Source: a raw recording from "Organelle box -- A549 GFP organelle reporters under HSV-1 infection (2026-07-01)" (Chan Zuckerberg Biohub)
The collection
Live A549 human lung adenocarcinoma cells, each well carrying one GFP-tagged organelle marker, were imaged uninfected or infected with mCherry-tagged herpes simplex virus 1 (HSV-1) at MOI 3, on a spinning-disk confocal. For this marker there are 9 uninfected fields (well A3) and 16 infected fields (well B3); fields of one well may overlap and are not independent replicates.

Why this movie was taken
It is an uninfected control field. Top left: GFP-tagged SLC3A2, a plasma-membrane marker, as a maximum projection that may not span the cells' whole depth. Top right: label-free phase reconstructed from brightfield, one plane. Bottom left: the viral mCherry channel, one plane; no virus was added here. Bottom right: Hoechst (DNA), one plane. There are 7 frames, at 0, 3, 6, 9, 12, 15 and 18 h after virus was added to the infected wells; 0.351 µm per pixel. Cells can move, divide or detach unseen between frames. Fluorescence is shown with fixed contrast and gamma 0.7, and the brightest parts can saturate. Bleaching, drift and focus are uncorrected. The field was not chosen for what it shows and may be uneventful.

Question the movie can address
What do the membrane marker, cell shape, nuclei and cell coverage do over 18 h without virus?

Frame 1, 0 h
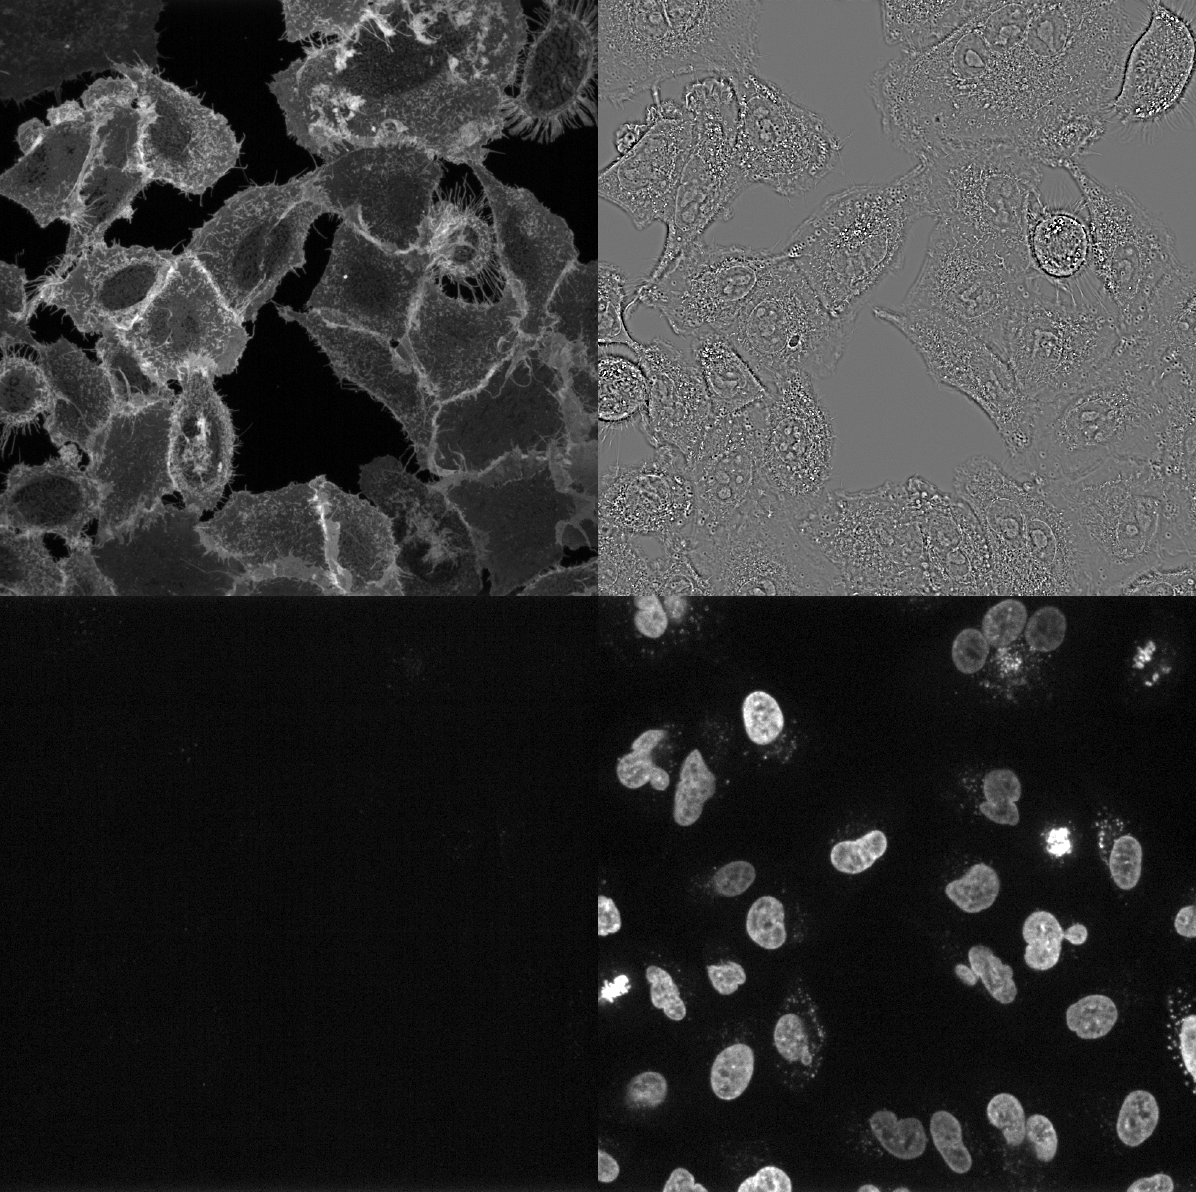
These A549 cells are an adherent lung carcinoma line growing as a loose, incomplete epithelial sheet. SLC3A2 (CD98 heavy chain) is a single-pass glycoprotein that partners with light chains such as LAT1 to carry amino acids across the plasma membrane, and it also binds β integrins. Its GFP tag should therefore report the membrane's shape and how much marker each cell holds there. HSV-1 remodels membranes and nuclei in infected wells, so this virus-free well shows what growth, migration and division do alone. The near-empty mCherry channel fits that.

The population is spread, viable and cycling. SLC3A2 outlines flat cells, fine protrusions and cell-cell borders, which probably look stronger because two membranes, often ruffled, stack in the projection. Expression varies between cells, and internal patches in a few may be endosomal pools or dorsal folds. Large cell-free gaps, about 16% of the field, leave room to spread. Two rounded cells, one right of centre and one at the left edge, hold compact, intense chromatin and bristle with probable retraction fibres, consistent with mitosis; a third at the upper right, with clumped DNA, is less certain. Many interphase nuclei are lobed, at least two carry a rounded bleb, and one broad cell appears to hold three nuclei, so irregular nuclei exist here without virus. Cytoplasmic Hoechst specks are probably dye in lysosomes or mitochondrial DNA.

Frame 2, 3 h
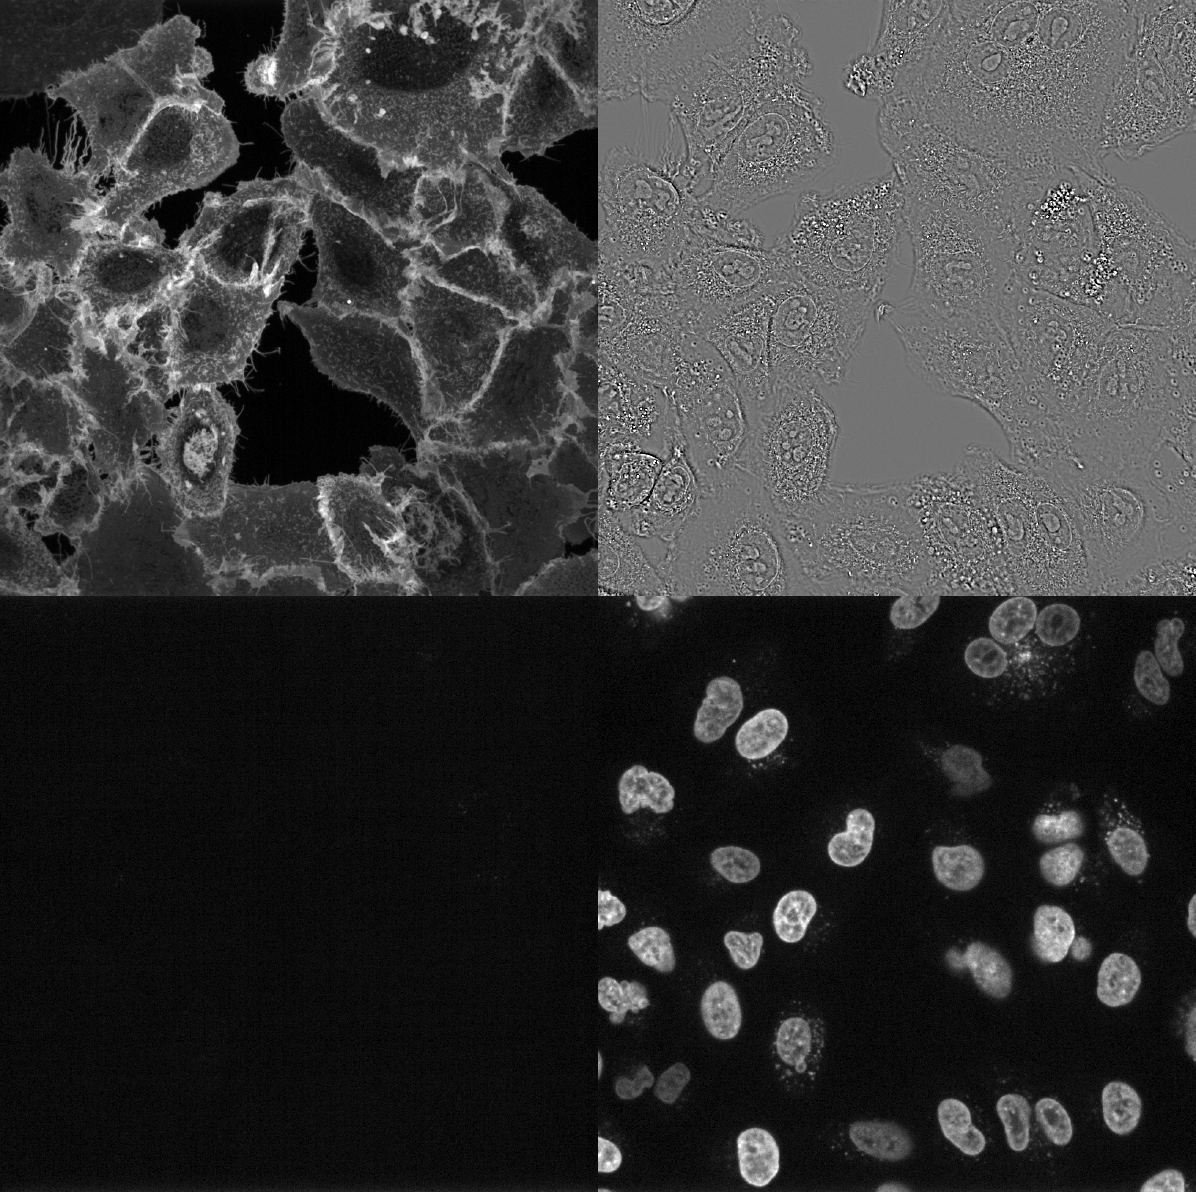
The sheet is dividing and closing its gaps, as healthy uninfected cells should. The mitotic cell right of centre has become two adjacent, decondensed interphase nuclei in flattened cells with SLC3A2-marked borders, so chromosome segregation, nuclear reassembly and respreading all fit within 3 h. Both daughters carry tight clusters of refractile granules in the label-free view, perhaps vesicles or lipid droplets shared out at division. The uncertain upper-right cell has also given way to a pair of nuclei in spread cells, supporting the earlier mitotic call. At lower left, two small dim nuclei in compact, abutting cells are probably new daughters. The left-edge mitotic cell's outcome is unclear: a multilobed nucleus now lies nearby and could come from faulty segregation or be a neighbour.

Cells have advanced into the upper central and left-hand gaps, probably by actin-driven protrusion; the lower central gap stays open. Bright SLC3A2 folds on several cells probably mark dorsal ruffling, where membrane stacks up in projection, rather than new synthesis. The trinucleate cell and both nuclear blebs persist, so such irregularities can last at least 3 h; two time points cannot show whether they are stable. mCherry remains near-empty.

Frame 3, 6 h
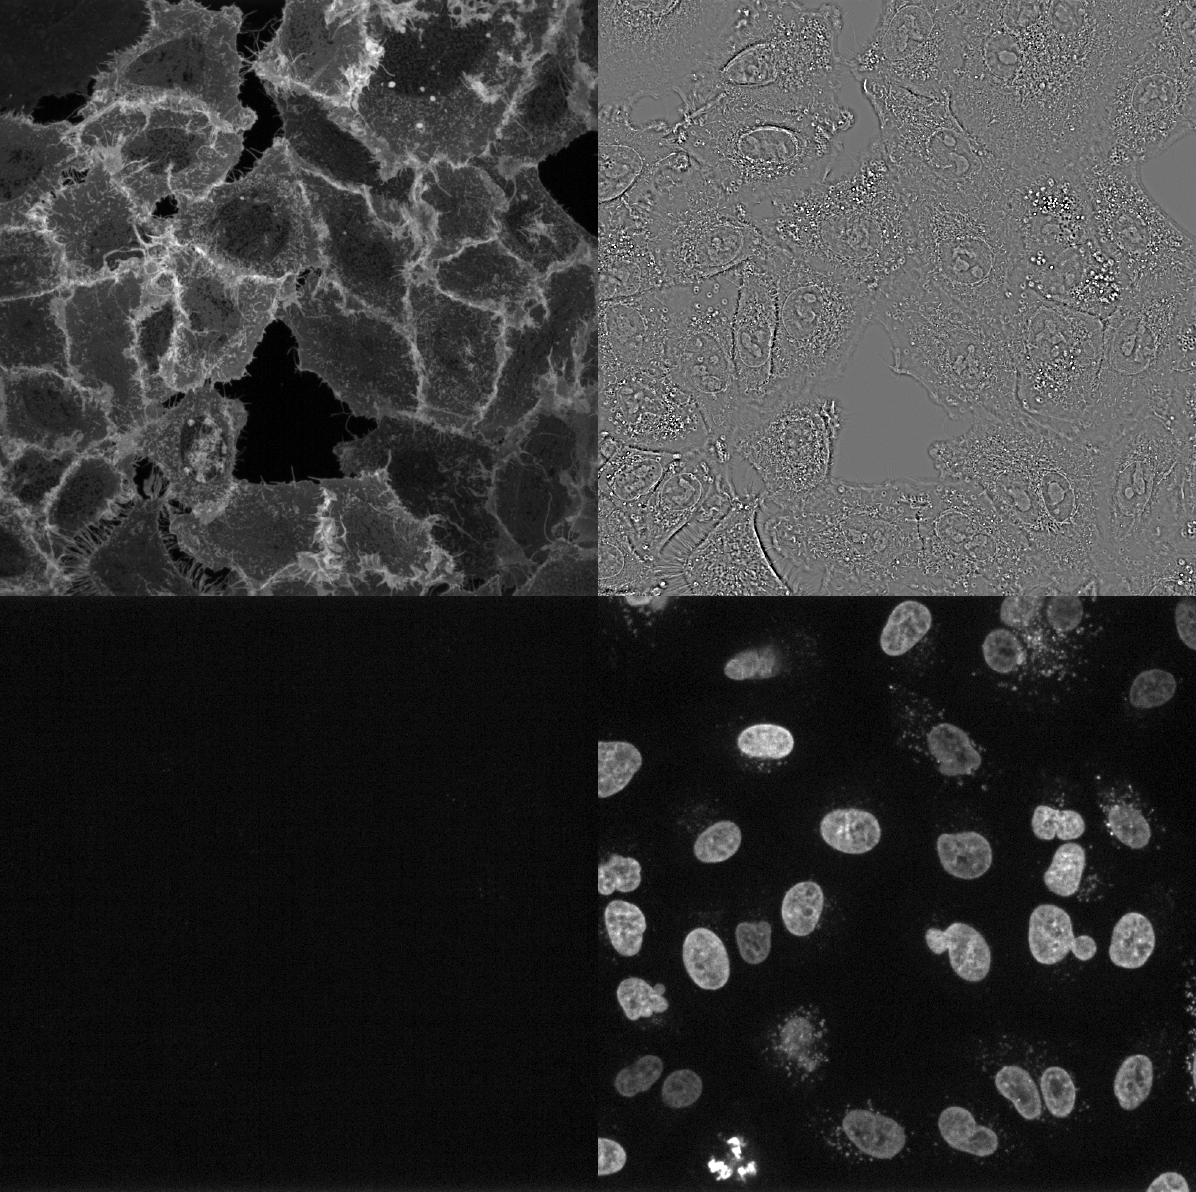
The sheet keeps tightening while individual cells leave it to divide. Cells bordering the central gap have spread into it, mostly from its right side, narrowing it by about a quarter and sealing its upper cleft, and the upper gap is now a thin channel. The bright SLC3A2 folds seen across several cells at 3 h have largely gone, leaving the marker mainly along cell-cell borders, although the trinucleate cell and the cell left of the gap keep bright patches; such turnover fits transient dorsal ruffles rather than lasting extra protein.

At the lower left, a formerly flat cell has pulled in, leaving retraction fibres strung to its neighbours, and its smooth oval nucleus has become intensely condensed, scattered clumps. This probably marks mitotic entry, possibly with disordered or multipolar chromosomes, but apoptosis remains possible. Its two small-nucleus neighbours are flatter, as expected for daughters respreading.

Two tethered nuclear blebs persist, but a bean-shaped nucleus near the centre is now oval, so nuclear shape here is partly stable and partly changeable. mCherry stays near-empty.

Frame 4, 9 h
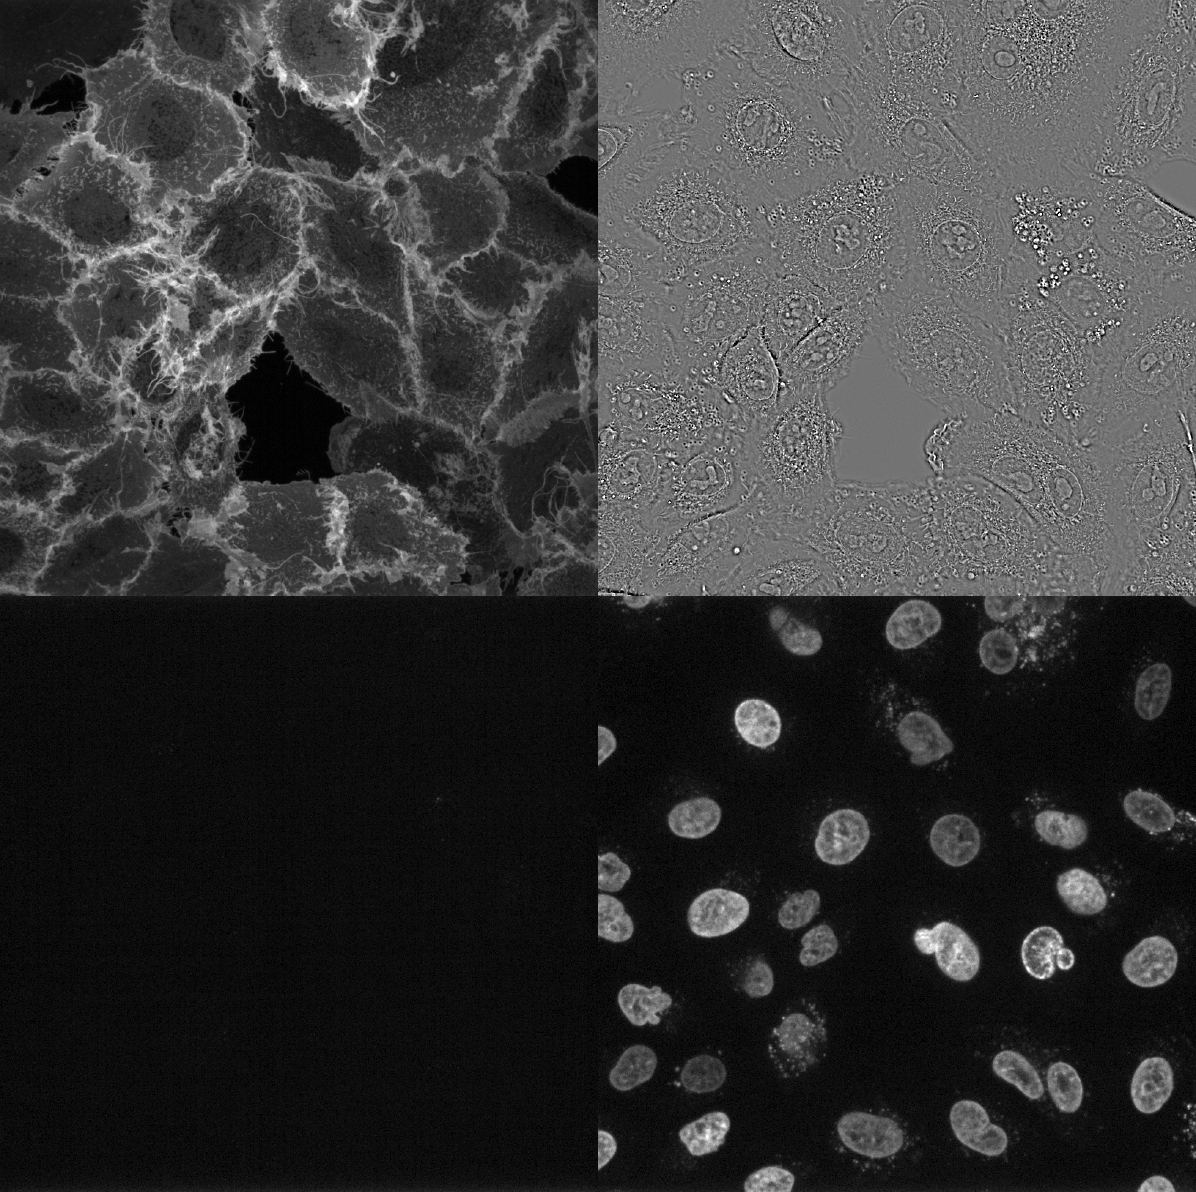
The sheet keeps dividing and filling space. The condensed, clumped cell at lower left has given way to two interphase nuclei in flattened cells, which settles 6 h's doubt: it was almost certainly mitotic, not apoptotic, and ended in two main nuclei. Left of the central gap, one oval nucleus has been replaced by two smaller ones in compact, sharply bordered cells, probably daughters of a division completed between frames. SLC3A2 is dense in the folds and fine protrusions there, as expected while daughters respread and re-form contacts.

Right of centre, a blebbed nucleus and its bleb have gathered chromatin into bright rims and clumps around dark interiors. Prophase condensation against the envelope or early apoptosis could do this. The cell has not clearly rounded. Herpesviruses are known to marginate chromatin, so this appearance alone is not diagnostic of infection; mCherry stays near-empty.

The upper channel has largely closed, and a ruffling cell margin has advanced into the central gap from its right side.

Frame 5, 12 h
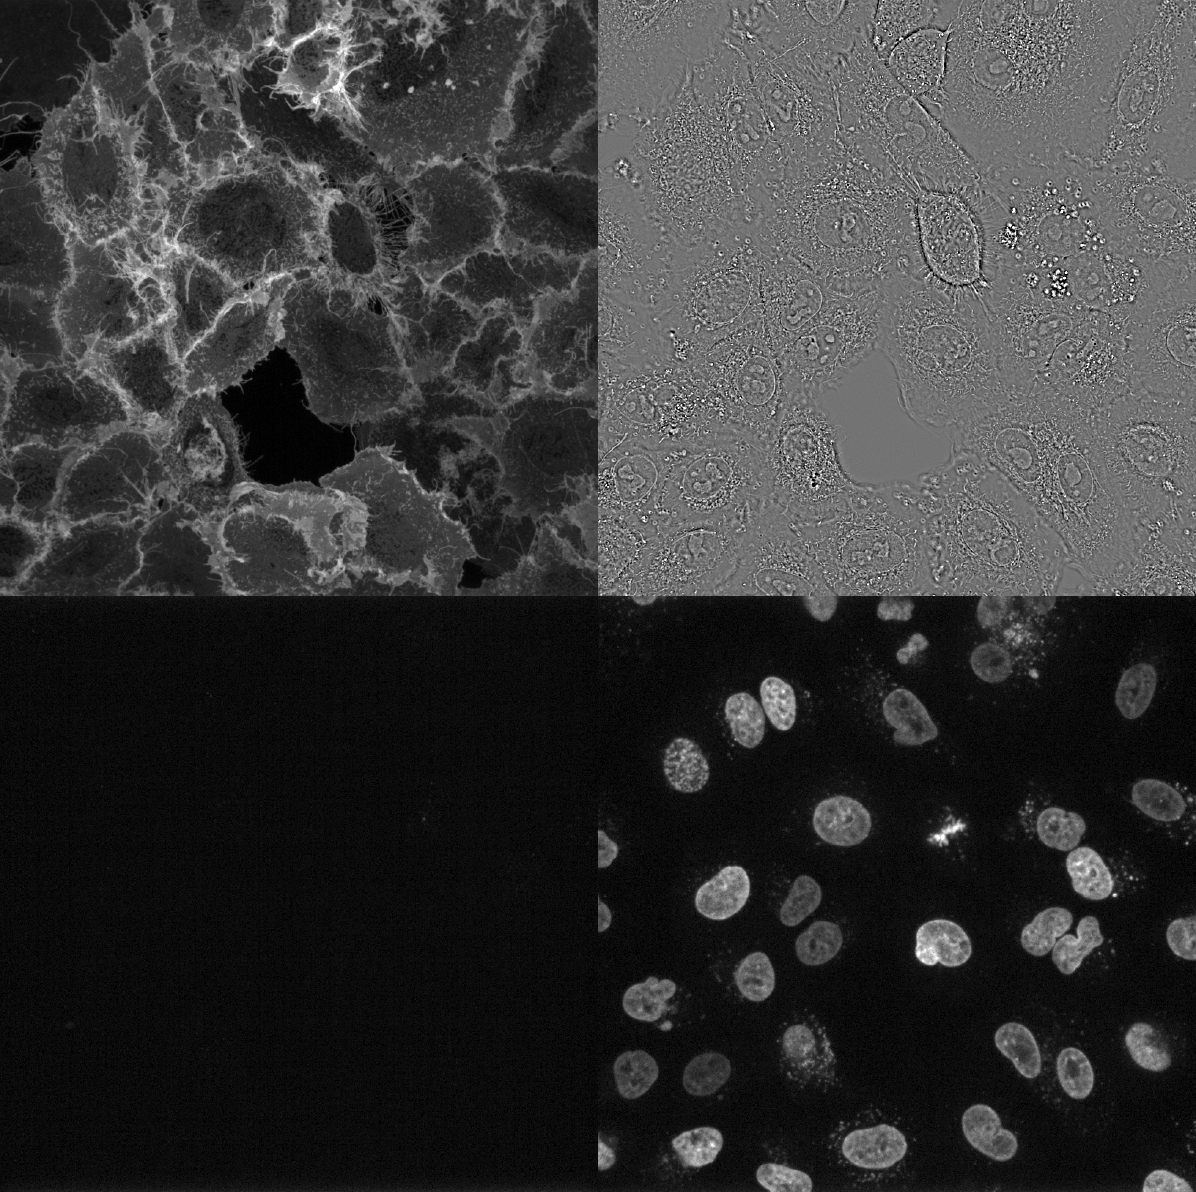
The sheet has entered a burst of division, showing that these uninfected cells still cycle as open space runs out. The blebbed nucleus with rimmed chromatin at 9 h has been replaced by two decondensed nuclei, so that was almost certainly prophase, not apoptosis. Both apparent daughters are indented or lobed, so division need not restore a smooth nucleus.

Just above centre, a formerly flat cell has rounded and condensed its DNA into a ragged plate, consistent with prometaphase or metaphase. Its SLC3A2-marked retraction fibres span the space it vacated, probably preserving adhesion for respreading. At the top, one nucleus has given way to two small, compact ones in tight, spiky cells, probably newly separated daughters. At upper left, another has become a side-by-side pair whose nucleoli roughly mirror each other, as sisters' often do; a nearby mottled nucleus may be in early prophase.

The central gap has changed shape but barely shrunk: cells advance at its upper right, while the ruffling margin on its right has withdrawn by about as much. mCherry remains near-empty.

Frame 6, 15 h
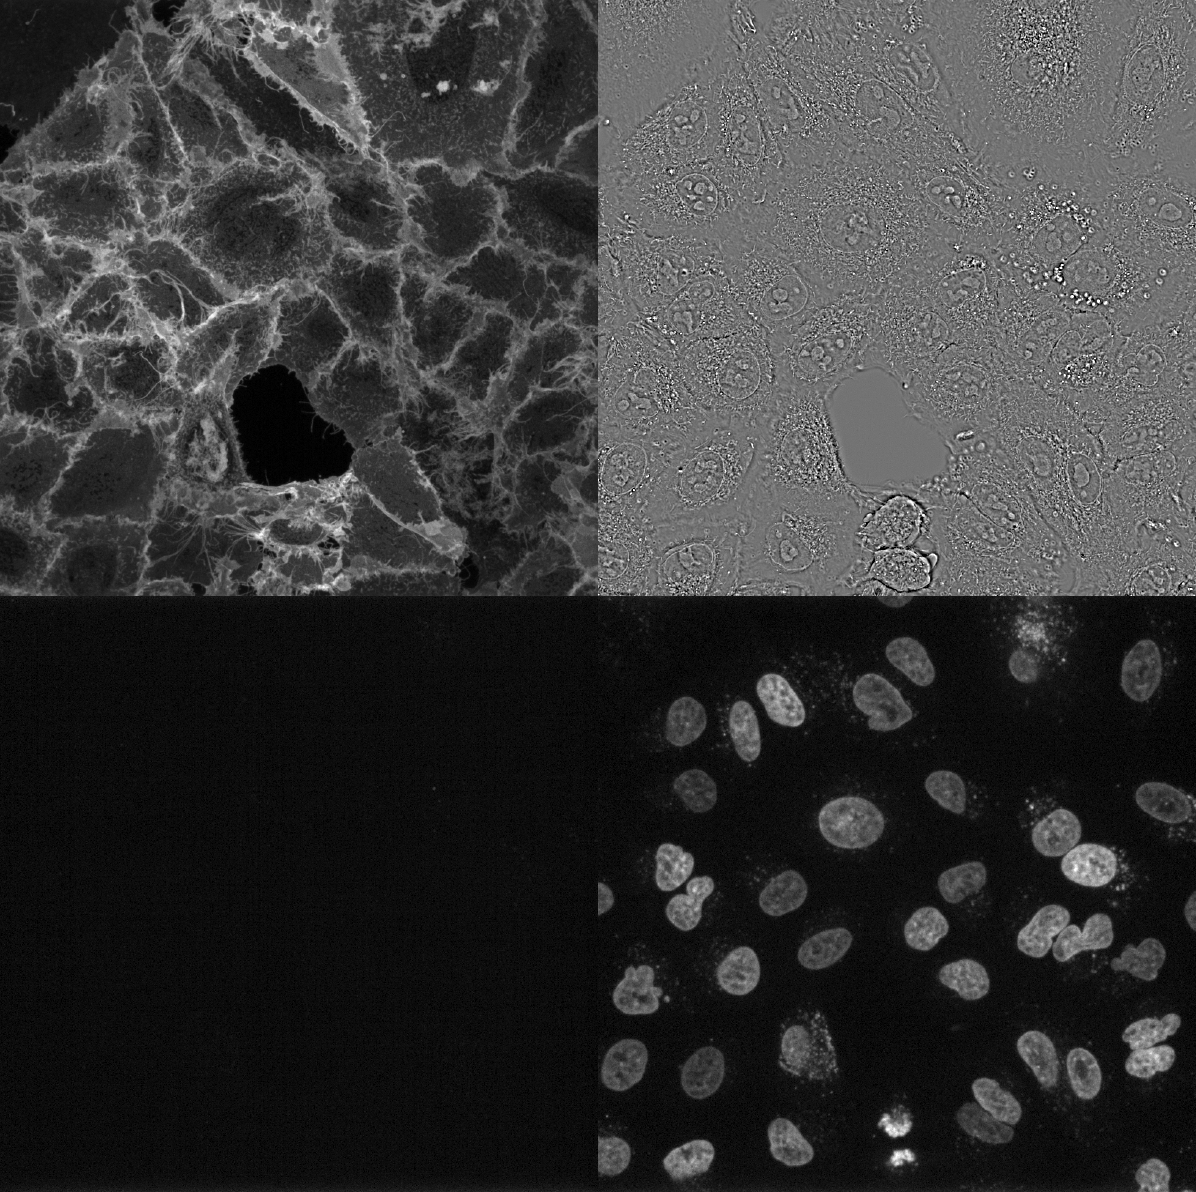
The burst of division has peaked for this movie, adding daughters to an almost closed sheet without virus. The metaphase cell above centre has given way to two decondensed nuclei, and SLC3A2-bordered cells now cover the area its retraction fibres spanned. In other epithelial cells, daughters respread along such fibres into the mother's footprint (PMC7614879), which fits. The mottled nucleus at upper left is now a pair, supporting the prophase call. Single nuclei left of centre and above the gap, and two at lower right, have also become probable daughter pairs; in one lower-right pair a new SLC3A2 border crosses the overlapping nuclei. The daughters left of centre are lobed although their mother was a smooth oval, whereas the blebbed nucleus above the gap gave rounder ones, so nuclear shape can change either way within one division.

Below the gap, a previously flat, ruffled cell has become two rounded, abutting cells, each with a compact DNA mass, consistent with telophase and cytokinesis. At the top, a compact daughter's nucleus has enlarged as its cell spread into an elongated, SLC3A2-rich shape.

The central gap has narrowed only about 6%: division adds cells, but closure needs daughters to respread and migrate, and rounding may temporarily withhold area. mCherry remains near-empty.

